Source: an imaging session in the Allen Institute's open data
# A motor cortex neuron that won, lapsed and won again

For twenty minutes, one excitatory neuron in a mouse's motor cortex controlled the animal's access to water. For the first seven minutes it did no better than its resting activity would have done. It then more than doubled its burst rate and won nearly every trial for six minutes, fell back for three, and returned to win the last sixteen trials in a row. The average activity of the cells around it hardly moved, although single cells rose and fell.

The neuron solved the task crudely. It burst about as often when bursting could earn nothing as when it could, and in the end it was so active that it held up the next trial. The two winning runs also took place in different surroundings: a small group of neighbouring cells almost stopped firing together during the first and was fully active during the second. The improvement may have been entry into a reversible state more than the steady building of a skill, although that reading rests on one lapse of eleven trials.

## The circuit and the task

Excitatory cells in layer 2/3 of primary motor cortex combine input from sensory cortex, frontal cortex and thalamus, excite one another, and drive the deeper cells that send commands out of the cortex. Usually nobody knows which of them matter for a given reward. A brain-computer interface settles this by making reward depend on one chosen cell, the conditioned neuron.

The mouse was a head-fixed male of nearly five months whose excitatory neurons carried the calcium indicator GCaMP6s. Twenty-four hand-picked cells, 125 µm deep, were imaged about 19 times a second through 3.7 minutes of rest and then 85 trials. I call the other 23 cells neighbours, although their distances from the conditioned neuron are unknown, as is the mouse's earlier training.

Each trial began with a water spout withdrawing and a tone sounding. Whenever the conditioned neuron's fluorescence exceeded a threshold, the spout stepped closer, faster for brighter signals. The rig registered threshold crossings in about 60 ms. Bringing the spout 6 mm within ten seconds was a hit, and a lick then released water. After a pause of several seconds, the next trial could not start until the neuron had been quiet for half a second.

Replaying the recorded fluorescence through a fitted copy of this rule reproduces all 85 outcomes, with a median timing error of 0.07 s. Such replays show what the same activity would have earned under other conditions. Below, ΔF/F is brightening relative to baseline, a burst is a rise of at least 0.8 ΔF/F, and firing is inferred from calcium after removing the background glow that all cells share.

In this task, Daie and colleagues (bioRxiv, 2026) found that conditioned neurons, chosen for weak responses to the start of a trial, typically become more active within tens of trials while most other cells change little. Their trial-by-trial analyses covered the first 40 trials. Here the lapse and the recovery both came later.

## 1. The conditioned neuron twice raised its burst rate

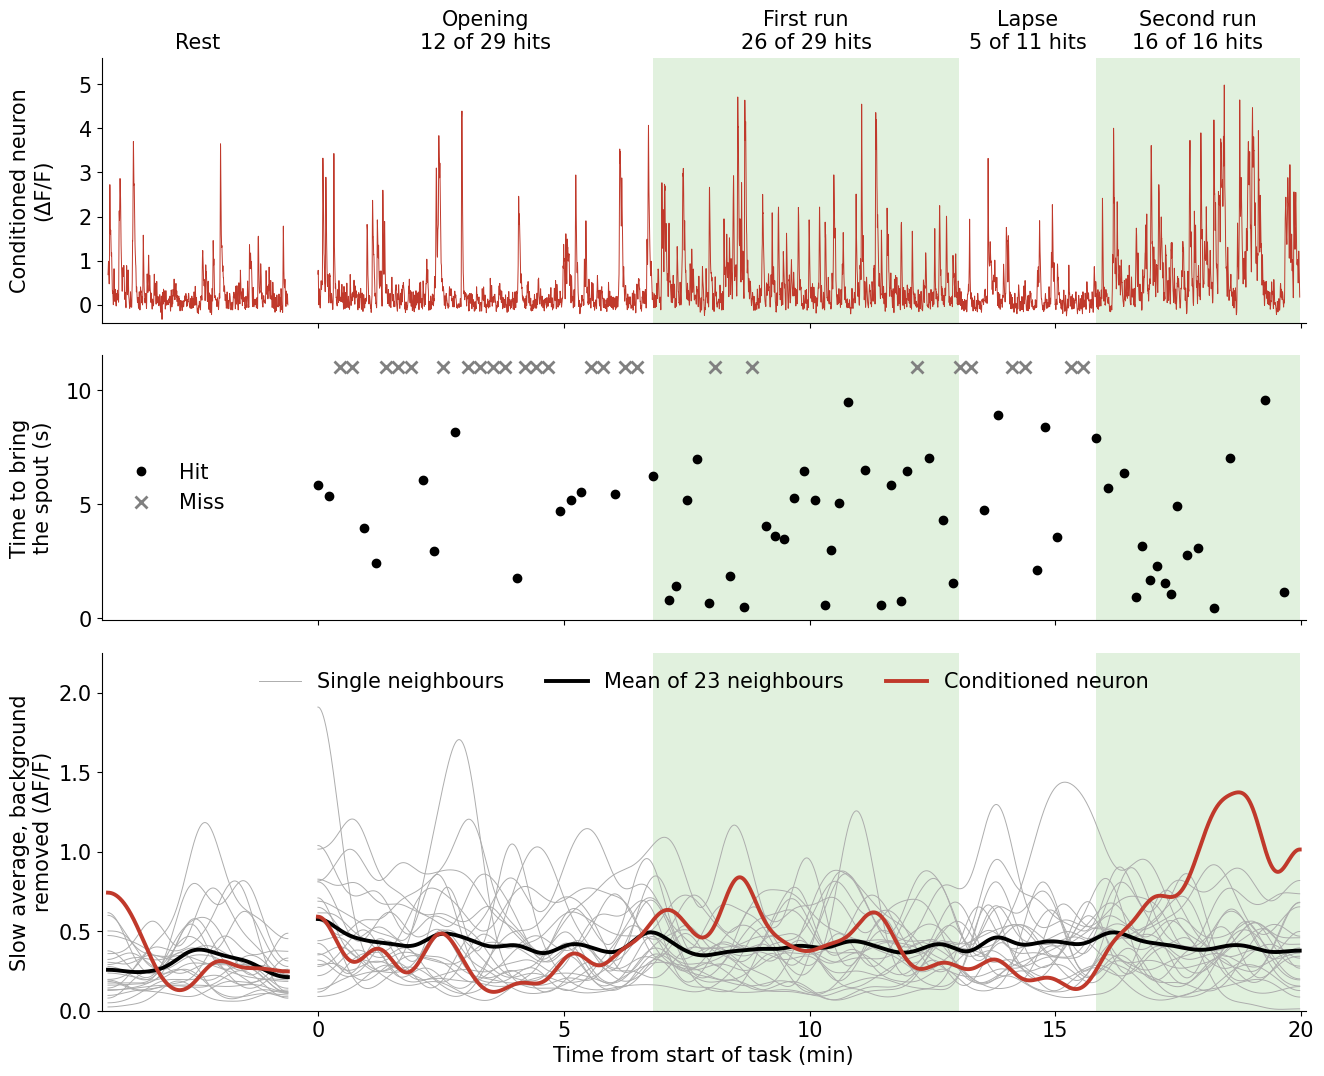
The hits fall into four stretches, with the two winning runs shaded in the figure. The neuron won 12 of 29 trials in the opening, 26 of 29 in the first run, 5 of 11 in the lapse and 16 of 16 in the second run. These boundaries were chosen from the outcomes, but shuffled trial orders rarely divided so sharply (p = 0.001). The evidence is more modest against a smooth, steady improvement (p = 0.04), or against streaks in which each hit simply favours another (p = 0.08).

The neuron burst 4.1 times a minute at rest, and 3.1, 7.4, 3.6 and 10.8 times a minute across the four stretches. Its bursts did not grow. Their median size was 2.6 ΔF/F in the opening, 2.1 in the first run and 2.5 in the second. Its resting activity, replayed as trials, would have won 52% of them, close to the opening and the lapse.

The experimenter raised the threshold by 7% for trials 11 to 29 and restored it just as the first run began, which looks suspicious. Yet with one fixed threshold throughout, the four stretches still yield 14, 26, 5 and 16 hits. Also removing the shared background and a slow brightening of the whole field leaves 12, 24, 4 and 15. The change therefore lies in the cell's activity. The easier threshold could still have helped to set it off, by bringing rewards sooner.

Bursts that come more often without growing suggest that the cell was being pushed into firing more frequently by its inputs. A change that disappears and returns within minutes is easier to explain by a switch in those inputs than by synapses strengthening, weakening and strengthening again. Lasting synaptic change could still determine how easily such a state is reached.

## 2. The extra bursts were not confined to trials

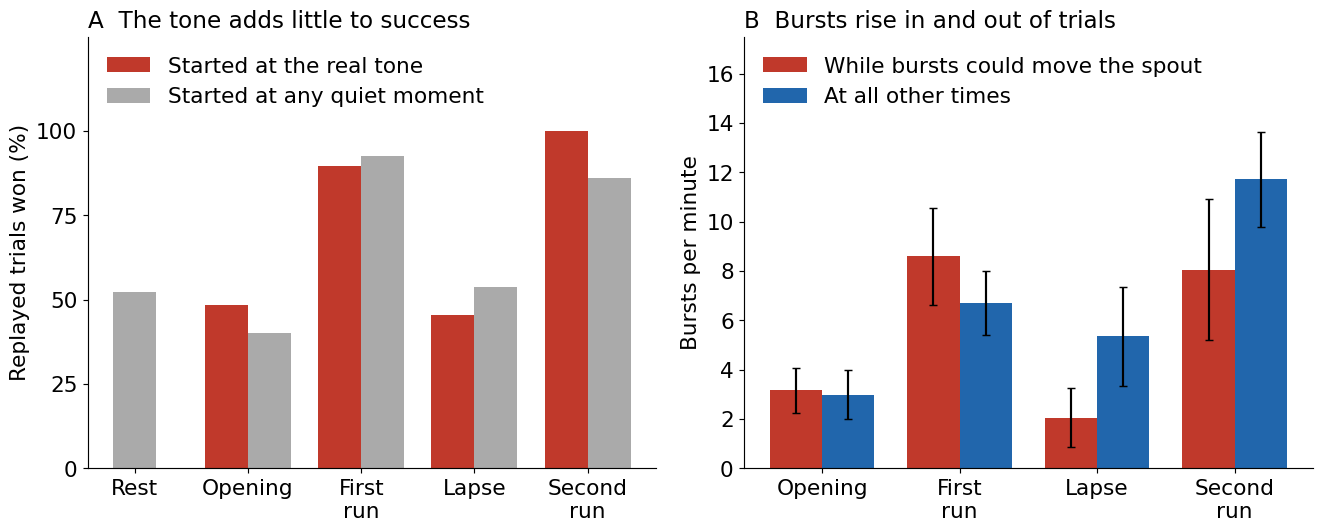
An efficient neuron would burst after the tone and keep quiet otherwise. This one won about as often when replayed trials began at arbitrary quiet moments in the same stretch (panel A). Real starts gave 61 wins at the fixed threshold, and arbitrary starts gave 58, with a 95% range of 51 to 65.

From the opening to the second run, bursts rose from 3.2 to 8.1 per minute while they could move the spout, and from 3.0 to 11.7 per minute at all other times (panel B, with counting errors). Of the 45 bursts in the second run, 37 came when they could earn nothing, which was three-quarters of the time. Part of the rise between trials comes with winning itself, because bursts tended to follow hits from the start. Between 1 and 5.5 s after a reward, the neuron already burst 6.7 times a minute in the opening, against 5.1 and 8.3 in the two runs.

Bursting between trials had a cost. Waiting for the neuron to fall quiet took 5% of the opening but 26% of the second run, and one wait lasted 28 s. The perfect second run thus paid 3.9 rewards a minute, no better than the 4.2 of the imperfect first. Daie and colleagues also saw the gaps between trials lengthen with learning.

Some timing may have been emerging at the end. The neuron's brightening after the tone grew from nothing in the opening to 0.47 ΔF/F in the second run. Real starts then brought the spout in 3.3 s on average, against 4.7 s for arbitrary starts (p = 0.04, one of four comparisons). However, any busy cell tends to rebound after being selected for quietness, and arbitrary quiet moments produced a rise of 0.27 by themselves.

The task probably favours this blunt solution. A burst during a trial brings water within about a second, while a burst between trials at worst causes an unsignalled delay.

## 3. The neuron stood out from its neighbours mainly in the second run

With the background removed, the conditioned neuron's mean signal was 0.31, 0.49, 0.19 and 0.89 ΔF/F across the four stretches. The neighbours averaged 0.44, 0.40, 0.42 and 0.42. They were more active than at rest (0.30), so the task engaged them, but their total did not follow success. A general rise in their activity cannot explain the runs. Together the neighbours predicted only 3% of the variation in the conditioned neuron's signal in held-out periods.

The flat average hides changes that cancelled. From the opening to the first run the conditioned neuron gained 0.18 ΔF/F, while three neighbours gained about as much or more and four lost 0.26 to 0.42. Only in the second run was it exceptional, standing 0.57 above its opening level, more than twice the change in any neighbour.

A few cells accompanied it from moment to moment. Its four closest partners correlated with it at 0.15 to 0.29, and two of them were already coupled to it at rest. The other two reached 0.29 and 0.19 during the task, against −0.09 for both at rest, when they were nearly silent. That absence of coupling at rest argues against light leaking between the cells. Both new partnerships were already present in the opening (0.37 and 0.25), so the task recruited them before performance improved. The second of these cells also followed the slow pattern, with means of 0.37, 0.52, 0.29 and 0.61 ΔF/F. Neither had a resolvable lead or lag on the conditioned neuron.

What drives this small set? One clue is that the conditioned neuron fired at twice its mean at the start of licking bouts that brought no water (145 bouts). Most came in the busy seconds after a reward, but nearby moments gave only 1.4 times its mean (p = 0.006). Of all 24 cells, it also followed small shifts of the brain in depth most closely (r = 0.37). These shifts are a sign of movement, and they changed its baseline far too little to mimic bursts.

My guess is that the neuron belongs to a group engaged by some action, perhaps reaching for the spout, and that the mouse learned to repeat that action. Licks register only when the spout is within reach, and body movements were not available, so the action cannot be named.

## 4. A separate trio withdrew during the first run only

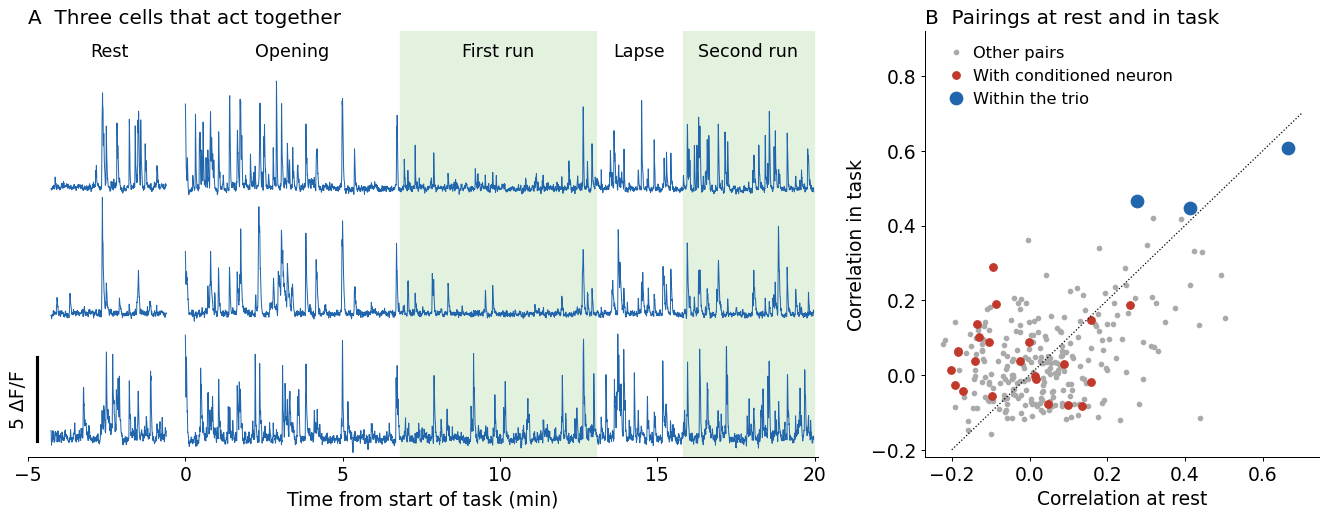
Most pairs of cells were nearly independent, with a median correlation of 0.03 after background removal. Only 10 of 276 pairs exceeded 0.3. The three strongest pairs joined the same three cells, at 0.45 to 0.61. They are unlikely to be one cell counted three times, since each had events of its own and their frame-to-frame noise was unrelated. The trio was already coupled at rest (panel B). Across all pairs, resting and task correlations resembled each other moderately (r = 0.42, against less than 0.14 in 95% of shuffles).

The trio produced large joint events 2.3 times a minute in the opening, 0.3 in the first run, 2.9 in the lapse and 2.4 in the second run (panel A). At one point it went almost five minutes without one, although the third cell still fired alone. Its overall firing roughly halved in the first run. The cells' baseline brightness held steady, so they had not drifted out of focus.

Their withdrawal began about two minutes before the first run, and their return came just before the lapse. That invites the idea that the trio opposes the conditioned neuron, but two results go against it. The trio's cells were uncorrelated with that neuron from moment to moment (−0.03 to 0.06), and they were fully active during its best performance. More broadly, the neighbours' changes on entering the first run bore little resemblance to their changes on entering the second (r = 0.22, p = 0.3).

Mice are known to pass through minutes-long performance states that track arousal and uninstructed movement (Hulsey and colleagues, Cell Reports, 2024). The trio might take part in a movement that the mouse gave up for a while, but the evidence is thin. Once the image had settled after the first few minutes, trio activity followed sideways shifts of the brain only weakly (r = 0.18), much as the other cells did (0.13). Those shifts were smaller in the first run than in the second, yet the mouse was not simply still, since it licked the spout more often (2.1 against 1.4 times a second).

## 5. Other cells marked the spout's arrival

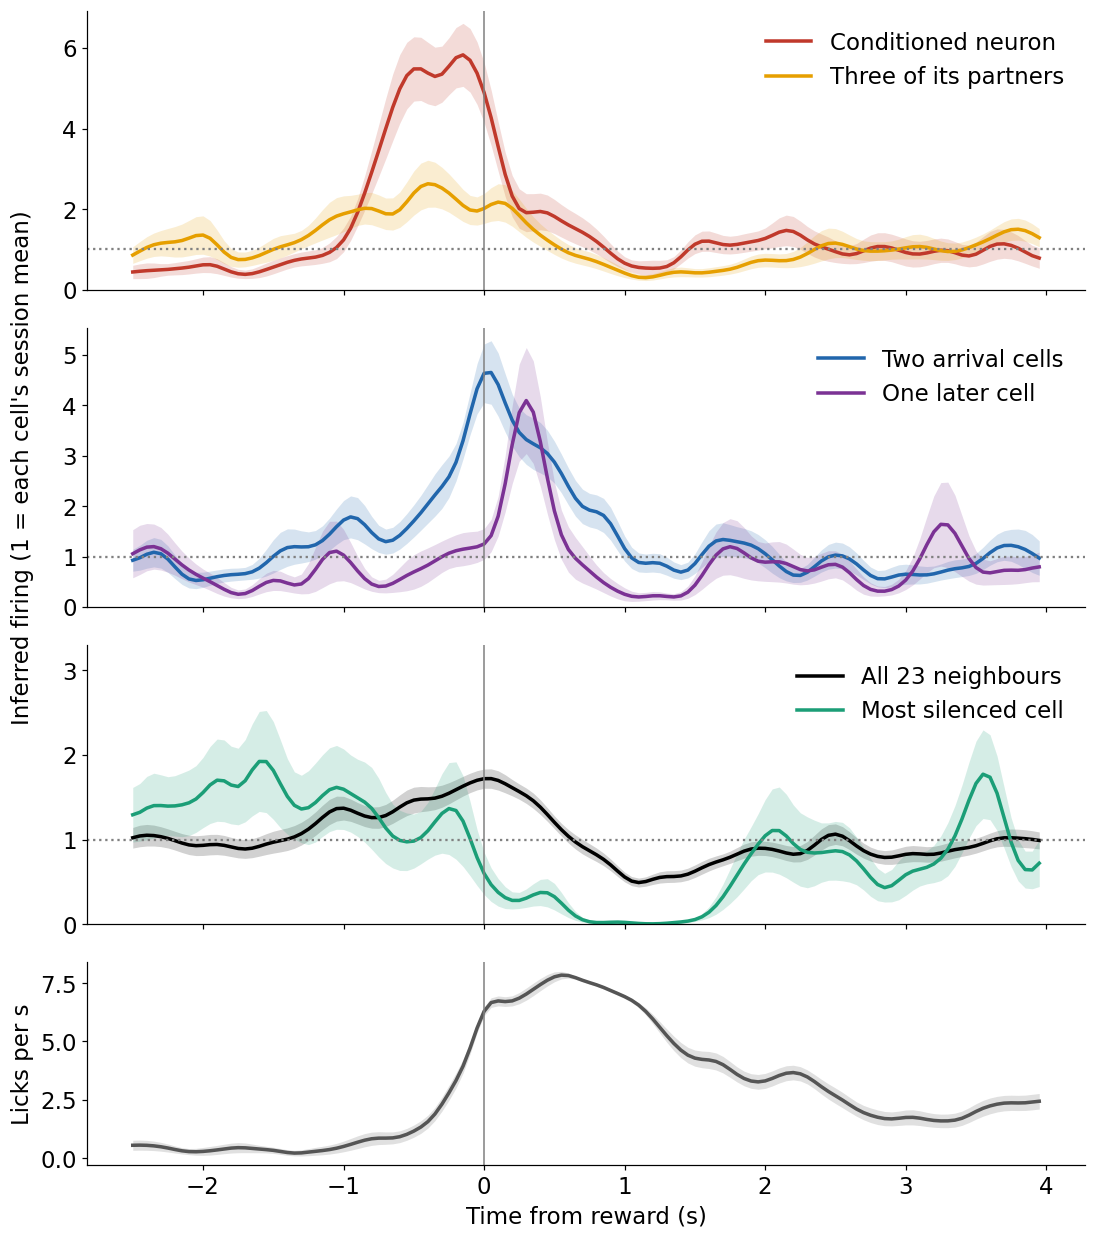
The figure follows the cells through the 59 rewards, with bands showing standard errors. In 48 hits a burst of the conditioned neuron delivered the spout, beginning a median of 0.71 s before the water. The other 11 were won on smaller or earlier fluctuations. Seven neighbours also raised their firing in the last second, to about twice their usual level, although the order among the early ones was not reproducible.

Three cells kept much sharper time. Two peaked within 0.05 s of the reward and a third at 0.30 s, and alternate trials gave the same peaks to within about 0.1 s. In the half second after reward they fired at 3.0 to 4.3 times their session means. At the start of unrewarded licking they reached only 0.7 to 1.5 times, so licking alone does not account for them.

Nor did the two arrival cells simply follow the conditioned neuron. After bursts that delivered the spout they fired at 4.2 and 3.3 times their means, but after bursts away from reward they stayed near their means. They began to rise before the water came, so they probably respond to the final approach of the spout or to the mouse's reaction to it. One also fired at 2.6 times its mean when the spout withdrew, so it does not signal success as such. The later cell could be responding to the water or the valve.

Signals that accompany success thus reach the local circuit within about a second of the burst that caused it. That timing would suit a reinforcement mechanism, although nothing here shows that these cells teach the others.

## 6. Drinking briefly quietened the circuit

Between 0.7 and 1.7 s after reward, the neighbours' firing fell to 64% of its session mean (p < 0.001 against shifted times). They began 37 bursts in these windows, where their average rates predict 112. Eighteen of the 23 were below their means, seven significantly. All the while the tongue was working at about six licks a second. Licking alone did not produce the pause, because in 26 sustained bouts without fresh water, at about five licks a second, the neighbours fired at 1.4 times their mean.

The most affected cell, which fell to 2% of its mean, followed a different rule. It fired at 2.2 times its mean when an unrewarded licking bout began, then dropped to 9% if the bout continued. It seems to mark the start of licking and to fall silent once the rhythm is under way, with or without water.

The brain shifted in depth by about a micrometre during drinking, and the shared background dimmed, so part of the fall in raw brightness could be optical. So small a shift is unlikely to hide most of the bursts. The deficit was similar with and without background removal, and one arrival cell averaged above its mean in the same window.

As a group, these cells seem more concerned with getting water than with consuming it. The pause could reflect local inhibition, or a loss of excitation if the rest of the body goes still while brainstem circuits sustain the licking rhythm. No inhibitory cells were recorded.

## 7. Trial onset recruited about half the cells, more strongly after a hit

At the start of a trial 19 of the 24 cells brightened, but much of that was shared background. With it removed, and compared with equally quiet moments, about half the neighbours responded, the nine strongest at 1.8 to 2.6 times their mean firing. The fastest was halfway up by the time of the tone, so it probably responded to the spout's withdrawal 0.18 s earlier. The slowest took another 0.35 s. The conditioned neuron responded more weakly, rising from the 0.6 expected after a quiet spell to 1.2 times its mean.

The neighbours' average firing at onset was 1.7 times their mean after a hit and 1.2 times after a miss. This held within stretches (p = 0.015), but it was not significant when measured as fluorescence, and no single cell showed it reliably. It need not be a memory of reward. After a hit the spout leaves from right at the mouth and travels further, which makes a stronger stimulus.

A larger onset response did not reliably predict winning that trial. Hits did follow hits more often than they followed misses, 78% against 50%. A state lasting minutes would produce this, but so would each success favouring the next, and 85 trials cannot separate the two.

## What this session suggests

This patch of cortex contained several loosely coupled parts: the conditioned neuron and its partners, a trio that came and went on its own schedule, and cells that marked arrival and reward. Success came without a rise in the neighbours' total activity, through a change in how often one cell produced a burst it could already make.

Daie and colleagues found, using photostimulation across days, that this kind of learning alters local connections, especially those of cells active before the trial starts. This session cannot test that. It does show that one neuron's gain can vanish and return within minutes, so a comparison of early and late trials can depend heavily on where it stops.

All of this comes from one mouse and 24 selected cells. Without a control period in which reward was independent of the neuron, learning cannot be firmly separated from spontaneous changes of state, or from rewards themselves making the cell more active. The protocol also scheduled a blue-light period of about 2.4 s after each trial, and the mouse had received an unidentified virus, so an optogenetic influence cannot be excluded. No cell responded clearly in that period, and the records do not establish whether any light was delivered.

